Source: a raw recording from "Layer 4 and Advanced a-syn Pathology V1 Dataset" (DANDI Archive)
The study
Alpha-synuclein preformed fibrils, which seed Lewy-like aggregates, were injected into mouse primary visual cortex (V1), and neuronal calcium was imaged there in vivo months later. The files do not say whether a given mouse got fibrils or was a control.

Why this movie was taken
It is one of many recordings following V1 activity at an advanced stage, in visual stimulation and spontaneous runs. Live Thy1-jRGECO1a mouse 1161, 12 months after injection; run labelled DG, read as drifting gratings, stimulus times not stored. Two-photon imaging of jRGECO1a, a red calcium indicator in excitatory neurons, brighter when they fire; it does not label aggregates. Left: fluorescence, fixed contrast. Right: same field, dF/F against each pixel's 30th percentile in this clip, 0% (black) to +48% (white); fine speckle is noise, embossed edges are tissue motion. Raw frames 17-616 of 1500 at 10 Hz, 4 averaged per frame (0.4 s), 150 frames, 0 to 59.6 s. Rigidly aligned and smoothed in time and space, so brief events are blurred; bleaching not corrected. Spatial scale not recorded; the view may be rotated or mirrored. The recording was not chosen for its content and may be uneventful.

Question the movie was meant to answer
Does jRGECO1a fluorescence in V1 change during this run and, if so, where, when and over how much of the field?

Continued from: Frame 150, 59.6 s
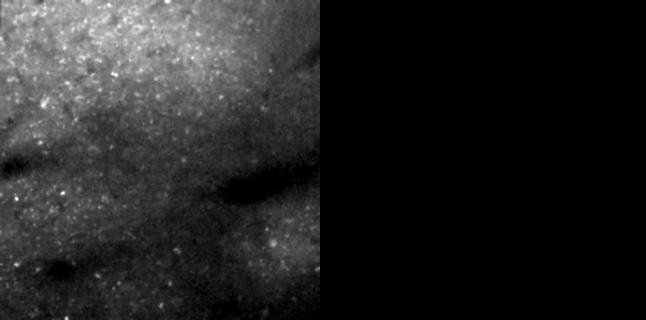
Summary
Excitatory neurons in V1 load calcium through voltage-gated channels when they spike, and jRGECO1a brightens until that calcium is cleared. Most of the signal here comes from neuropil, so it mainly reports the pooled activity of axons and dendrites, with sparse compact sources, probably somata, standing out.

The network alternated between shared surges and lulls on a level that fell by nearly a quarter. It peaked at 1.6 s, with small waves at 4.8, 8.0 and 10.4 s. Surges of about 8-17% above the preceding low peaked at 13.2, 16.4-16.8, 21.2, 25.6, 28.8, 37.6, 40.4, 44.8, 48.8, 53.6 and 56.4 s, mostly losing half their height within about a second. Late surges were not consistently smaller; they look weak because they start below the dF/F reference. The longest lull ran from about 32 to 36 s, and the signal was lowest at 59.2 s.

Compact sources kept their own timing and became rarer after about 20 s. Some cells fired repeatedly, such as one in the mid-upper tissue near 4.8, 8, 17, 37 and 45 s.

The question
Yes: jRGECO1a fluorescence changes repeatedly, over essentially the whole field. Neuropil swings are similar in proportion under the vessel shadows and in open tissue; vessels look inert in dF/F because dim areas are damped. Compact sources add local changes, as at 13.2 s, when bright cells and a diagonal chain light in the upper tissue.

Much of the fast swing is probably neural. Stable puncta held within a few percent while surrounding neuropil moved 9-17%, which argues against illumination, bleaching or blur, and the steepest drops are within reach of Thy1-jRGECO1a's decay (half in 110-180 ms, PMC6181368). Small tissue shifts occur, for example before 48.8 s, but do not track the surges. The slow decline is less certain and may combine bleaching, drift and reduced activity; a later stretch of another grating run from this animal shows almost none.

The surges tend to recur about every 4 s, as they do in that run and in one other animal's grating run, but not in two spontaneous runs or a fourth grating run. This suggests timed gratings drive part of them, but without stimulus times visual drive cannot be confirmed. Fibril effects cannot be judged.

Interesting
1. The 4 s rhythm holds about 28% of the variance of the detrended field signal. It could be the grating cycle, with the irregular waves coming from arousal. Confidence is moderate. Stimulus timestamps, with pupil and running recorded, would test it.

2. Neuropil between the smaller vessels, and less strongly beyond the large one, rises more than the field average at 37.6, 48.8, 53.6 and 56.4 s, even after correcting for damping. This could reflect regionally weighted input, or tilt and uneven optical quality. Confidence is moderate for the pattern, low for its cause. Mapping retinotopy would help.

3. Some compact sources brighten before the neuropil, at 28.0, 48.0 and 51.6 s, but across the clip the number of active sources matches the neuropil best with no lag, so consistent leader cells are not shown. Confidence is low. Unaveraged traces with neuropil subtraction, compared with shuffled surge times, would test whether the same cells lead repeatedly.

